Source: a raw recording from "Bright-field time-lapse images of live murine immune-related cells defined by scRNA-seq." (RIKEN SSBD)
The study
Single live mouse cells were filmed in bright field, then isolated by an automated cell picker and profiled by single-cell RNA sequencing, which gave each cell its type. One set covers three cell lines (T cell, leukemia, hematopoietic progenitor), apparently imaged as a mixture (inferred from the file name); another covers primary blood T and B cells.

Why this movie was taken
It is one of many recordings collected to pair a cell's label-free appearance over time with its sequencing-defined type; it was not chosen for any event. It follows one cell assigned to the T cell line. No treatment or control is recorded; medium, temperature and substrate are unknown. Greyscale transmitted light, 20x objective, one focal plane; brightness is optical contrast and depends on focus, with no reporter. 30 frames, 1 min apart, 0 to 29 min. The field is a 32 x 32 µm crop, enlarged 4x (0.08 µm per pixel as shown; original 0.32 µm), with fixed contrast and no frames dropped or averaged. The crop appears re-centred on the cell in each frame, so travel cannot be read.

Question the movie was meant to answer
What do the outline, size and internal texture of this live cell look like from minute to minute, and do they change over the recording?

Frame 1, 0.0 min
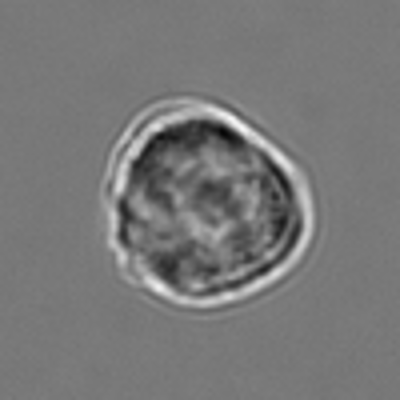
This is a single mouse T-cell-line lymphocyte, apparently not attached to any neighbour. Contrast comes only from how its membrane, cytoplasm and organelles bend light. Lymphoid cells like this generally carry a large nucleus within a thin layer of cytoplasm. Beneath the membrane, a cortex of actin and myosin sets the outline: even tension rounds the cell, while local actin growth or weakening of the cortex pushes out ruffles or blebs. The recording asks how much outline, size and texture vary over half an hour in a cell later typed by its RNA.

The cell now looks intact, with a sharp, continuous boundary and a richly mottled interior. At roughly 16 µm across it is larger than a resting blood T cell, as expected for a growing, cycling line. It is not a relaxed sphere: one side tapers to a blunt corner, and the opposite side has an uneven edge with a second, thin contour outside the main rim. That contour is probably a low membrane fold or shallow bleb, although membrane at another focal height could look similar. The curved line inside the blunt side may be the nuclear margin or a diffraction fringe. The mottling probably mixes chromatin and organelles, and I see no condensed chromosomes or cleavage furrow. One frame cannot show whether the asymmetry is active.

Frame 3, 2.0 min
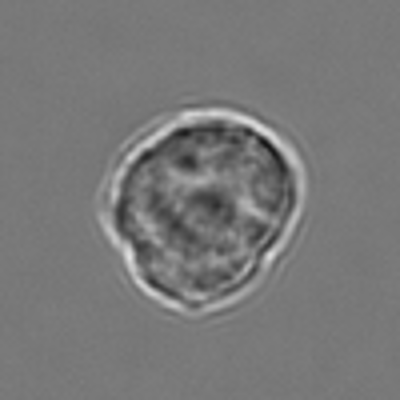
The cell is actively reshaping its surface, which answers the earlier doubt about whether its asymmetry was static. By 1 min the blunt corner has rounded off and the flank beside it has flattened. By 2 min indentations on opposite flanks set off a broad lobe, about 11 µm across its base and tipped by a small point. Projected area falls by about a tenth over the two minutes, as the loose outer contour disappears, so this looks like redistribution of membrane and contents rather than swelling. Probably cortical actomyosin tightened near the notches while the cortex between them yielded or actin pushed outward; some rolling of the cell could contribute. Paired notches can resemble early cytokinesis, but the neck is wide and I see no separated chromosomes.

The mottling also rearranges within a minute, through internal movement, rotation or focus. A darker central patch recurs, possibly a nucleolus; its concentric pale ring at 1 min could partly be diffraction from a rounded body. The curved inner line fades at 1 min and returns on the same flank, about 1 µm inside the rim. It may therefore be a standing structure that only sometimes comes into focus, such as a nuclear margin or a membrane fold, and these frames cannot choose between them.

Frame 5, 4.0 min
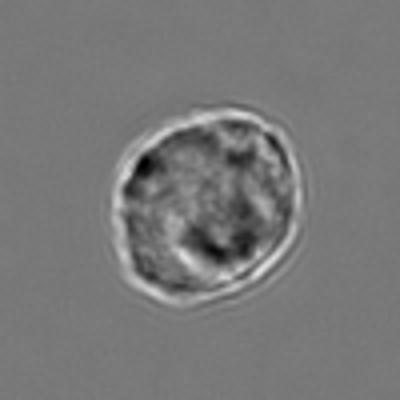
The cell lets its notches go: they shallow by 3 min, and by 4 min the lobe has merged into a compact, slightly angular oval. A committed cytokinetic furrow would normally deepen, so this reversal favours transient cortical contraction, probably local actomyosin tightening and then relaxing. At 3 min the cell shows a thin outer contour along one shoulder and a wavy inner line along the opposite flank, both much reduced a minute later, so membrane folds or shallow blebs probably form and flatten within about a minute.

The interior changes more than the outline. By 4 min dark clumps stand out, one against the membrane and a pair deeper in, bordered by a bright arc facing the smoother former lobe. That arc could be the edge of the nucleus or of an organelle cluster, brought into view as the cell turned; a focus shift would also sharpen it, and the thinner rim makes that plausible. The central dark patch no longer keeps its place, which weakens the nucleolus reading.

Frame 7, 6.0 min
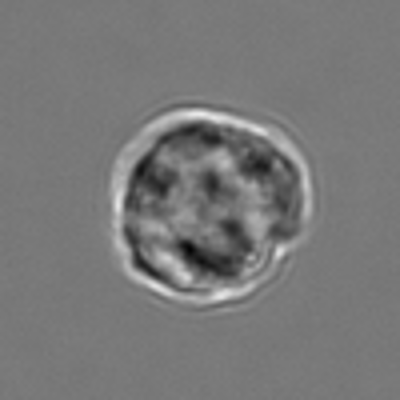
The cell starts a new round of surface remodelling, on the flank that was smooth at 4 min, and begins to turn. By 5 min that flank carries two small bumps while the opposite side rounds into an even curve. By 6 min the cell has one broad bulge there, ending in a sharp notch. The mottled interior swings by about 20° in that minute, and the notch lies about 25° farther round in the same direction than the edge of the larger bump, so much of this change is probably one feature carried round and deepened as the cell turns. Overall size stays about 16 µm, so the bulge itself probably reflects contents shifting locally as the cortex tightens at the notch and yields beside it, or actin-driven protrusion. The notch has no clear partner opposite, which again argues against a division furrow. A pale margin about 1 µm wide now follows the far shoulder, probably a shallow bleb or thin fold free of organelles, though tilted membrane could look similar.

Inside, the dark band and its bright border persist in altered form from 4 to 6 min, so they probably mark a real structure, such as a nuclear edge or organelle cluster. A small ring near the notch could be a vesicle or folded membrane.

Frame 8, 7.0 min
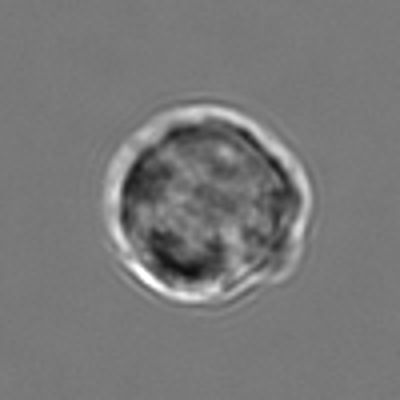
The cell keeps its notch but turns the sharp step beside it into a small flap: the end of the 6 min bulge now overhangs the notch as a pale pocket about 1-2 µm wide, with few visible granules. It is probably a bleb, where membrane lifts off the cortex and fluid enters ahead of organelles, or an actin-supported fold; bright field cannot separate these.

The notch and the dark internal band both move about 2 µm around the cell in the same direction, roughly 20° of turn. This supports rotation of the cell or coordinated flow of cortex and contents, and means some earlier shape changes may have been partly rolling. The central patch and several clumps fade, so the turn is not purely in-plane, or focus has shifted.

The band persists as a deeper crescent, probably an organelle cluster or nuclear edge, while the small ring disappears, favouring a transient fold over a lasting vesicle. The pale shoulder margin also persists, outliving the earlier one-minute folds. Size holds near 16 µm, with no sign of net swelling.

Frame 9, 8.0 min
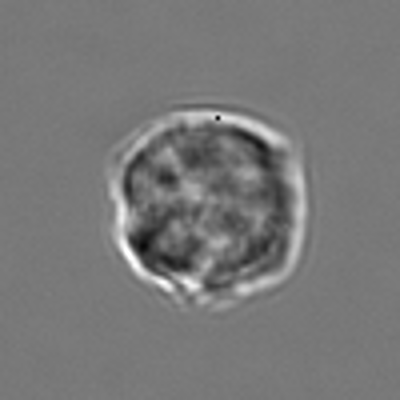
The cell goes on turning while it extends the flap into a broad surface pocket. The notch now lies about 6 µm farther round the edge, roughly 40°, if it is the same notch. The pocket is about 2 µm wide, sits between the outer rim and a curved inner line, and contains grey material. This fits a bleb or an actin-supported fold, with the inner line as the old cortex or a new one forming.

The dark crescent shifts in the same direction by 2-3 µm and splits into two patches. Because it lies nearer the centre, that smaller distance is also about 30° of turn, and the mottled interior as a whole swings by about the same angle. Rotation of the cell or a coordinated swirl of its contents therefore accounts for most of the notch's move, leaving only about 10°, or 1-2 µm, for surface remodelling. Travelling blebs ("circus movements"), known in other rounded cells, are not needed to explain it.

On the opposite shoulder, the pale margin collapses to a faint outer contour beside a shallow dent, as a retracting bleb or fold would. With size still near 16 µm, the cell is probably redistributing fluid and membrane rather than swelling.

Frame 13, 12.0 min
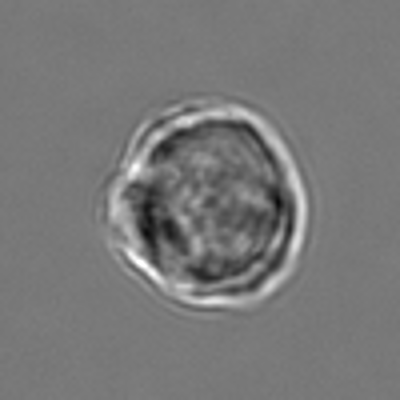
The cell stops turning and keeps remodelling its surface, now with a long-lived pocket on one flank and a fresh bulge opposite. From 8 to 11 min its interior holds nearly the same orientation. The pocket stays on roughly the same flank from 8 to 12 min and spreads along it, ending with a sharp inner line 1-2 µm inside the rim. T-cell blebs measured elsewhere expanded in about 19 s and retracted in about 32 s (PMC7028084), so a single bleb lasting four minutes is unlikely. A stable fold, repeated yielding over the same cortex, or the edge of an off-centre nucleus fits better.

The opposite side changes faster. An outer contour returns along its shoulder by 9 min, and the dent below it at 11 min becomes a pale bulge by 12 min, leaving the dark clumps inside. That fits local cortical yielding, with fluid entering ahead of organelles, or a thin actin-driven fold; a small turn of roughly 10-15° in the last minute could contribute.

The cell passes through a squarish outline at 10 min yet remains about 16 µm across. Its centre now looks finer-grained and more uniform, perhaps because the nucleus has turned into focus.

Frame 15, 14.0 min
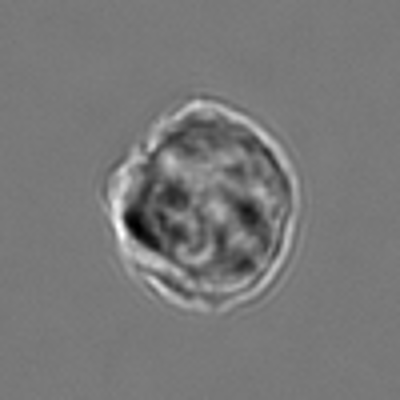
The cell loses its most durable surface feature and builds a new pocket on a neighbouring flank. The broad pocket seen from 8 to 12 min narrows by 13 min to a faint line against the rim, so a fold of fixed shape and the edge of a nucleus that stays put both fit less well. Meanwhile the bulge on the other side becomes a small pale bleb or fold bounded by a notch. By 14 min dark material lies against the rim near that site, while a pocket about 5-6 µm long opens farther round.

The small protrusion may have retracted as another opened beside it, or spread sideways. From 13 to 14 min clumps on opposite sides of the cell swing round in the same sense, by about 10° on one side and 35° on the other, and the interior as a whole by about 20°. Rotation therefore contributes, with some rearrangement on top; it runs opposite to the turn between 5 and 8 min.

The fine-grained centre turns coarse within a minute, and a hook-shaped line about 3 µm across appears, perhaps a nuclear or membrane fold; a changed focal level could contribute. The continuous rim and steady size of about 15-16 µm argue against lysis or swelling.

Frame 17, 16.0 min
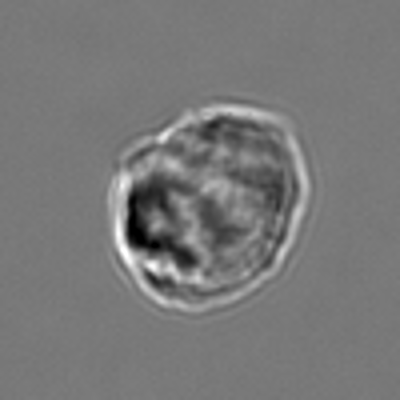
The cell flattens its surface and then rebuilds pockets within two minutes, so its cortex still cycles between yielding and recovery. By 15 min the small bleb and its notch have smoothed into an even oval, and the 5 µm pocket has shrunk to a low cap. By 16 min a shallow pocket about 1 µm deep has formed near the old bleb site, again ending in a step. A locally weak cortex may be giving way repeatedly, though an actin-supported fold remains possible.

The dark material by the rim shifts about 30° around the cell by 15 min while the clump on the far side barely moves. By 16 min the main mass is back near its earlier position, now a broken C about 5 µm across. This fits internal rearrangement or tilting better than the steady rotation I favoured at 14 min.

The C is probably an organelle cluster, perhaps pressed beside the nucleus; the far clump and the hook-shaped line have faded, by movement or changed focus. Size stays near 16 µm.

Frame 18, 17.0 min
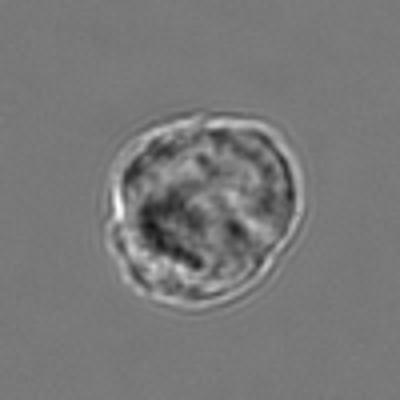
The cell closes the shallow pocket that formed by 16 min and opens a smaller one about 7 µm farther round the edge. The old site is now a smooth curve with dark patches just inside it, as if cytoplasm and organelles filled in behind a recovering cortex. The new pocket, roughly 3 µm long and 1 µm deep, bulges below a small notch beside the dark cluster. It is probably a bleb over freshly weakened cortex, though a membrane fold could look similar.

The far end of the dark C and a small point on the rim both stay almost in place, so whole-cell rotation does not explain the pocket's shift. Yielding at a new place also weakens my 16 min idea of one repeatedly weak spot.

The C keeps its broad shape but its outer side draws about 1 µm inward from the membrane, so the cluster probably persists without being anchored there. Its paler look may partly be focus. The outline is slightly more compact, with no sign of swelling.

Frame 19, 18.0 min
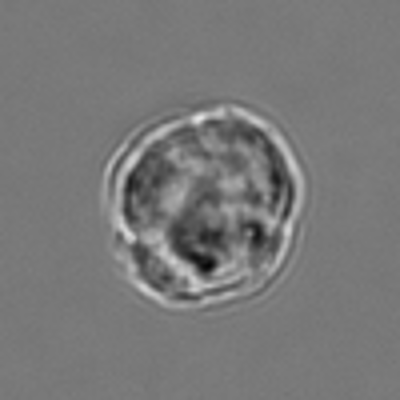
The cell now yields along several stretches of its surface at once, instead of at the single small pocket seen at 17 min. A thin outer contour lifts about 1 µm off the main rim for roughly 10 µm along one shoulder, ending at the notch above the old pocket. Beyond that notch the old pocket has not simply closed: its rim draws in slightly, but a bright inner line 5-6 µm long now sets off a wedge 2-3 µm deep filled with dark, granular material. Organelles as well as fluid have probably entered it, or membrane is folded over that part of the cell. The shoulder contour is probably a shallow bleb or fold. On the opposite flank, a dent and an inner line set off another pale, shallow bulge, so any local weakening of the cortex is widespread.

The dark C tightens: its tip stays within about 1 µm of its place while its outer arm draws some 2 µm inward. Pivoting or tilting of an organelle cluster fits better than whole-cell rotation. A nearby dark spot now has a bright centre, perhaps a vesicle, though changed focus could create that ring. Size stays near 15-16 µm, without swelling.

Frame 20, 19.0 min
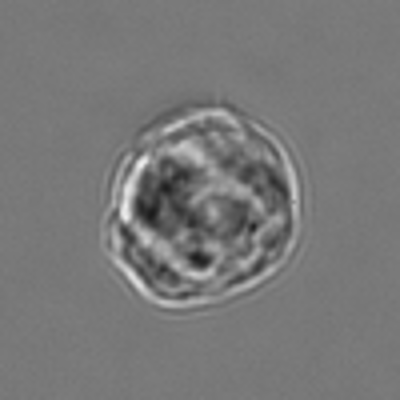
The cell breaks its long shoulder contour into shorter folds while smoothing the opposite flank, so surface yielding moves again within a minute. The shoulder rim now has a gap, with the outer contour remaining beside only about 4 µm of it. Farther round, the rim hooks inward where a second contour begins, so the membrane probably overlaps there as a fold or the edge of a bleb. Past the old step, the neighbouring flank pushes out slightly.

Inside, a pale line runs 1-2 µm beneath much of the far side, with dark granules between it and the rim. A cytoplasm-filled bleb over older cortex could look like this, as could the edge of an off-centre nucleus.

The C breaks up: its tip stays nearly in place, its arm fades, and dark clumps appear by the shoulder. Tilting or changed focus explains this better than in-plane rotation. The bright-centred spot is now a small dark dot, weakening the vesicle reading. Size stays near 16 µm.

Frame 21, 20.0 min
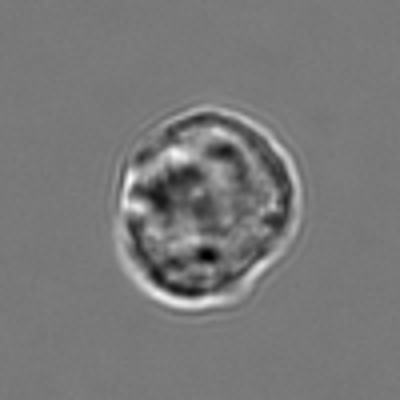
The cell flattens the folds it carried at 19 min and yields instead on the flank that was smooth then. The shoulder's gap and separate outer contour have nearly gone, and the inward hook farther round is now a continuous edge, so those overlaps were probably short-lived folds or blebs taken back by a recovering cortex. On the far side a dent has formed beside a small pale bulge, about 1 µm deep and with few visible granules. It is probably a new bleb over locally weakened cortex, though an actin-supported fold remains possible.

The dark tip of the former C stays within about 1 µm, and the cluster by the shoulder persists in altered form, so the cell has not turned much in-plane. The pale inner line fades from the far side while a similar arc appears 1-2 µm inside the neighbouring flank, which weakens the old-cortex reading. Tilting of the nucleus could do this, but the broader rim and dark band beneath it suggest focus shifted too. Size stays near 15-16 µm.

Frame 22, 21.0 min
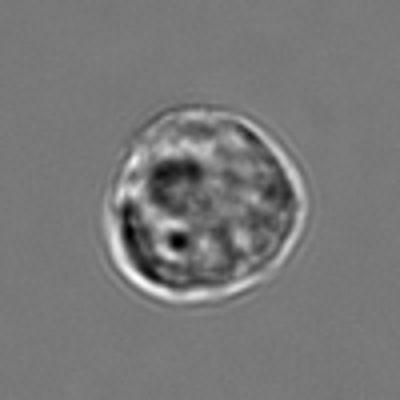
The cell takes back the bulge it made at 20 min: the dent beside it has gone, and that flank is now almost even. A recovering cortex pulling in a bleb or fold within a minute fits this. The opposite end of the same side now draws out into a blunt corner without a pale pocket, so contents probably pushed outward with the membrane. Size stays near 15-16 µm.

Inside, the dense spot shifts about 2.5 µm around the cell, roughly 35-40° if it is the same body, and gains sharper bright flanks. It is probably a compact refractile granule or lipid droplet, since such bodies change their halo with focal height. The nearby dark cluster leaves the membrane and gathers into a C about 4 µm across, its outer part moving the same way while its inner end barely shifts. Internal rearrangement or tilting therefore explains more than simple rotation. The pale arc seen at 20 min nearly vanishes, weakening the nuclear-edge reading.

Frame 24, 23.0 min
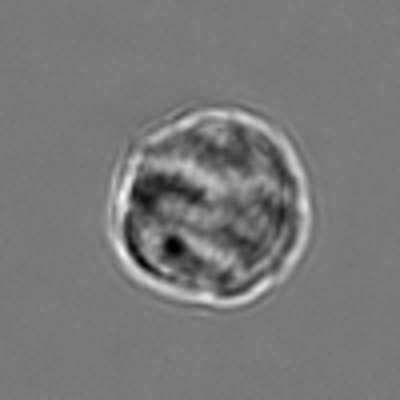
The cell makes and takes back another surface bulge within two minutes, while a separate layer persists beneath its opposite flank. At 22 min a lobe about 8 µm wide rises beside a sharp notch; by 23 min both have smoothed away, consistent with the cortex contracting locally and then relaxing. The blunt corner from 21 min also rounds off, and a pale line appears 1-2 µm inside the neighbouring rim. It persists to 23 min, when the rim below it forms a small step. This is probably a shallow bleb or fold over older cortex; because the line returns as the centre turns fine-grained at 22 min, a nuclear edge remains possible too.

The dark C closes into a ring about 4 µm across, then opens into a band reaching the membrane, probably an organelle cluster tilting or rearranging. The dense spot fades at 22 min but returns within 1 µm of its earlier place, supporting a lasting granule that left focus briefly. Size stays near 16 µm.

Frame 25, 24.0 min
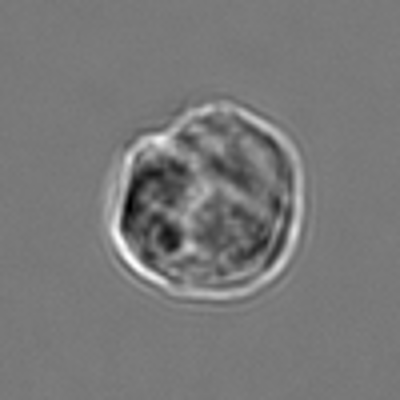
The cell cinches one flank while the layer beneath the opposite flank lengthens. A notch about 1 µm deep cuts into the side that was only flattened at 23 min, setting off a lobe roughly 10 µm wide. Cortical actomyosin probably tightened there, pushing contents into the lobe. Nothing indents opposite it, so this still does not look like a division furrow.

The pocket's inner line roughly doubles in length to about 8-9 µm, and the step in the rim at 23 min is now smooth. A bleb peeling sideways off older cortex could do this, but the line has now been present in three successive minutes, longer than a single T-cell bleb usually lasts (under a minute in PMC7028084). With dark granules only on its inner side, it fits the edge of an off-centre nucleus or a stable fold at least as well.

The dark band splits and curls along the membrane as an arc. The dense granule stays within about 1-1.5 µm but looks larger and less regular, as if slightly defocused or touching other organelles, so local rearrangement or tilting fits better than whole-cell rotation. Size holds near 15-16 µm.

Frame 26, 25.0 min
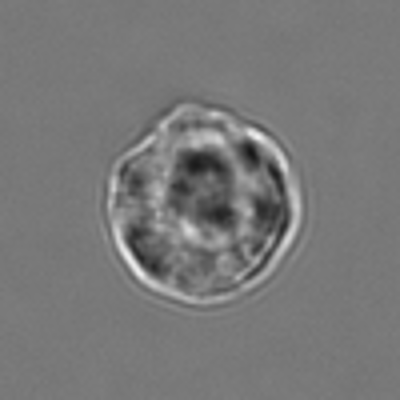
The cell relaxes its cinched flank and reorganises its interior while keeping the inner line opposite. The 1 µm notch opens into a nearly straight edge, again a reversible contraction rather than a division furrow. Beside it, the former lobe narrows to a low cap about 6-7 µm wide with a thin rim, probably a shallow bleb or fold over locally yielding cortex.

Inside, the dark arc leaves the membrane, and a dark, clumpy body about 5 by 6.5 µm appears near the centre, ringed by paler cytoplasm. It is probably the organelle cluster tilted or carried inward; part of the nucleus with nucleoli is possible, as is another focal level. I cannot identify the dense granule, so it has moved, merged or left focus.

The pocket's inner line shortens to 6-7 µm but stays in place through this rearrangement, which argues against simple whole-cell rolling. If the central body is nuclear, a line that does not move with it is not the nuclear edge; if it is an organelle cluster, an off-centre nucleus could have stayed where it was. A stable surface fold fits either case, whereas one bleb lasting this long is unlikely. Size holds near 15 µm.

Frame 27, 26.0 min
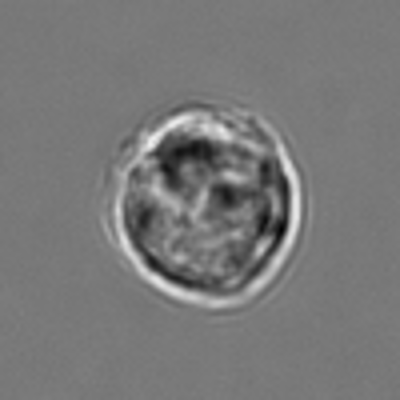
The cell takes back its low cap and yields on two other stretches of surface. The once-straight flank and the cap beside it become one smooth curve with a thicker rim, as a recovering cortex would make. Farther round from the cap, a thin-rimmed pocket about 5 µm long and up to 2 µm deep opens over a bright inner line. Grey material inside it suggests a bleb already filling with cytoplasm, or a fold. On the other side, a broken, uneven contour lies 1-1.5 µm outside the main rim for roughly 8 µm, probably a thin membrane fold or shallow bleb, since a diffraction fringe should be more even.

The older pocket's inner line breaks into a bright bar 2-3 µm long and a second short segment farther along the same flank. That layer is therefore interrupted but still present.

The central clumpy body opens into a dark arc near the smoothed flank and a separate dark patch. This weakens the nuclear reading from 25 min and favours organelles rearranging or tilting, though the heavier dark band under the rim suggests focus shifted. Size stays near 15-16 µm.

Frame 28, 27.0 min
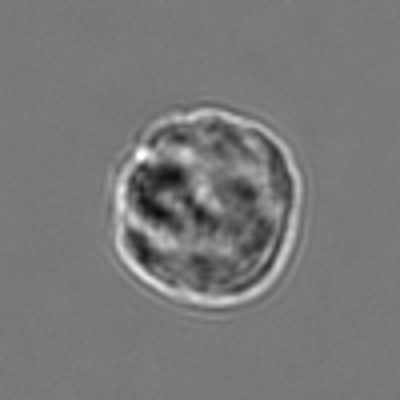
The cell takes back the pocket and loose contour it made by 26 min and yields on the flank that had just smoothed. A continuous rim now covers the pocket site without the bright inner line, and the broken outer contour has gone. Both were probably blebs or folds lasting about a minute or less. Between a small notch and a refractile spot, the once-smooth flank bulges outward as a low lobe about 4-5 µm long, with dark material already inside. The cortex probably yielded there; the spot, about 1 µm wide, may be pinched membrane or a granule at the surface.

The older pocket's inner line is continuous again for 6-7 µm, about 1 µm inside the rim, so that layer outlasts the short-lived folds around it.

Inside, the dark arc shifts roughly 3 µm and curls into a broken ring, and the interior as a whole swings by about 30°, while the separate patch moves only about 1 µm. Rotation probably carries part of the change, with organelle rearrangement or tilting for the rest, and the thinner rim suggests focus also changed. Size holds near 15-16 µm.

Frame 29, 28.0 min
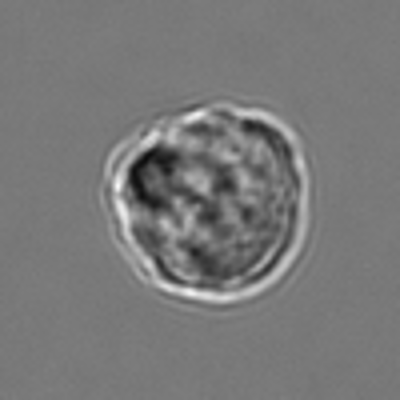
The cell takes back the lobe it made by 27 min and loosens a long stretch of membrane beside it. The lobe's site is now a nearly straight edge with a gap in the main rim, and the refractile spot has gone, which favours briefly pinched membrane over a lasting granule. From there a thin outer contour runs roughly 13 µm around the flank, about 1 µm outside the main rim. It is probably a shallow bleb or fold: fluid from the flattening lobe could have spread into it, though tilted membrane could look similar.

The older pocket's inner line stays in place, and a matching arc appears farther along the same side. That layer may be peeling sideways, but a line now following so much of the rim makes an off-centre nuclear edge harder to dismiss.

The dark broken ring becomes a C about 4 µm across, its closed side against the loosened flank, so the organelle cluster probably shifted or tilted outward. The finer-grained centre may partly reflect focus. The main body stays near 15-16 µm.

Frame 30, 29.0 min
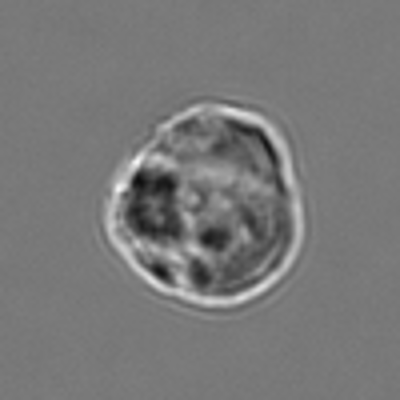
The cell resolves its loosened flank in two ways. Along the upper part the outer contour is largely gone and the rim is continuous, apart from a small step. Lower down the main rim has moved out about 1 µm to where that contour lay, making a blunt corner. A recovering cortex in one stretch and cytoplasm filling a shallow bleb in the other would explain this. The opposite flank draws in about 1 µm, giving a rounded-triangular outline.

The older pocket's inner line persists for 5-6 µm, but the arc I thought might extend it has gone, with dark clumps now near the rim there. That weakens both sideways peeling and a long nuclear edge.

The dark C fills out into a broken ring about 4 by 5.5 µm, while distinct clumps and a small bright-centred ring appear elsewhere, through organelle rearrangement, tilting or changed focus. Size remains near 16 µm: over 29 minutes the cell keeps remodelling its outline and interior without visible division, lysis or net swelling.

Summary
This T-cell-line lymphocyte appears to keep its volume roughly constant while reshaping its surface minute by minute. Membrane over an actin-myosin cortex can be pinched where the cortex tightens, bulge where it yields or actin pushes, and flatten when the cortex recovers. Bright field shows the shapes, so this mechanism is inferred. T-cell blebs measured elsewhere expand and retract in under a minute, and appeared only after Arp3 knockdown, not in control cells (PMC7028084). One-minute frames cannot follow single blebs, and many pale edges here may be actin-supported folds.

Paired notches framed a broad lobe at 2 min and were gone by 4 min. From 5 to 8 min the interior turned by roughly 70°, and a notch and its overhanging flap travelled round with it; the turning then stopped. A pocket lasted from 8 to 12 min and faded by 13 min. From 14 to 21 min shallow bulges and folds came and went at several sites, often between successive frames. At 24 min one flank was cinched; it had relaxed by 25 min. An inner line on the opposite flank lasted, with breaks, from 22 to 29 min.

From about 6 min the dark, probably organelle-rich clumps lay mostly in the same half of the cell, except at 25-26 min, and inner lines mostly on another side. No division, lysis or net swelling was seen.

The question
The movie answers partly. Outline: clearly yes, it changes, from tapered (0 min) to squarish (about 10 min), scalloped (18 min), notched (24 min) and rounded-triangular (29 min). Size: the projected equivalent diameter stays at 15.0-16.4 µm, largest at 0 min when the outer contour is included, with no upward trend. One focal plane cannot show constant volume. Texture: it changes from diffuse mottling in the first 3 min to coarse dark clumps by 4 min, which then come and go without a further trend; they are strongest at 16 min and clear at 6-7, 18, 24 and 29 min. Focus, tilting and true organelle movement remain mixed. One cell cannot show whether these features typify T cells. In the same set, another T-line cell and a leukemia cell stayed nearly round, whereas a progenitor cell remodelled at least as much, so an active outline does not by itself mark this line.

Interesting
1. Inner lines recur on one flank through most of the movie, with dark clumps mostly away from it after 6 min. This could be lasting cell polarity, an off-centre nucleus or a stable fold. Oblique illumination is less likely, because other cells of the set show no line on that side, though lighting could differ between wells. The line kept its side when the contents turned by 70°, so it is probably not fixed to them. In chemokine-activated T cells, organelles group toward one side (PMC13503823), but no stimulus is recorded here. My confidence in recurrence is high, in polarity moderate to low. Rotating the sample and adding membrane and nuclear dyes would separate these.

2. Notches relax within about 1-2 min (2-4 and 24-25 min). Transient actomyosin contraction could cause this; confidence is moderate, since rolling could contribute. Image F-actin and myosin at 1-5 s intervals, with and without a ROCK inhibitor. An early stress response is also possible, so add annexin V and a viability dye.

3. The contents swing as a block at times (5-8 min one way, 13-15 min back, partly reversed by 16 min). Rolling of a loosely held cell or cortical flow carrying organelles could cause this; confidence in the turning is moderate, in its cause low. Track beads bound to the surface together with mitochondrial, centrosomal and DNA labels in z-stacks.

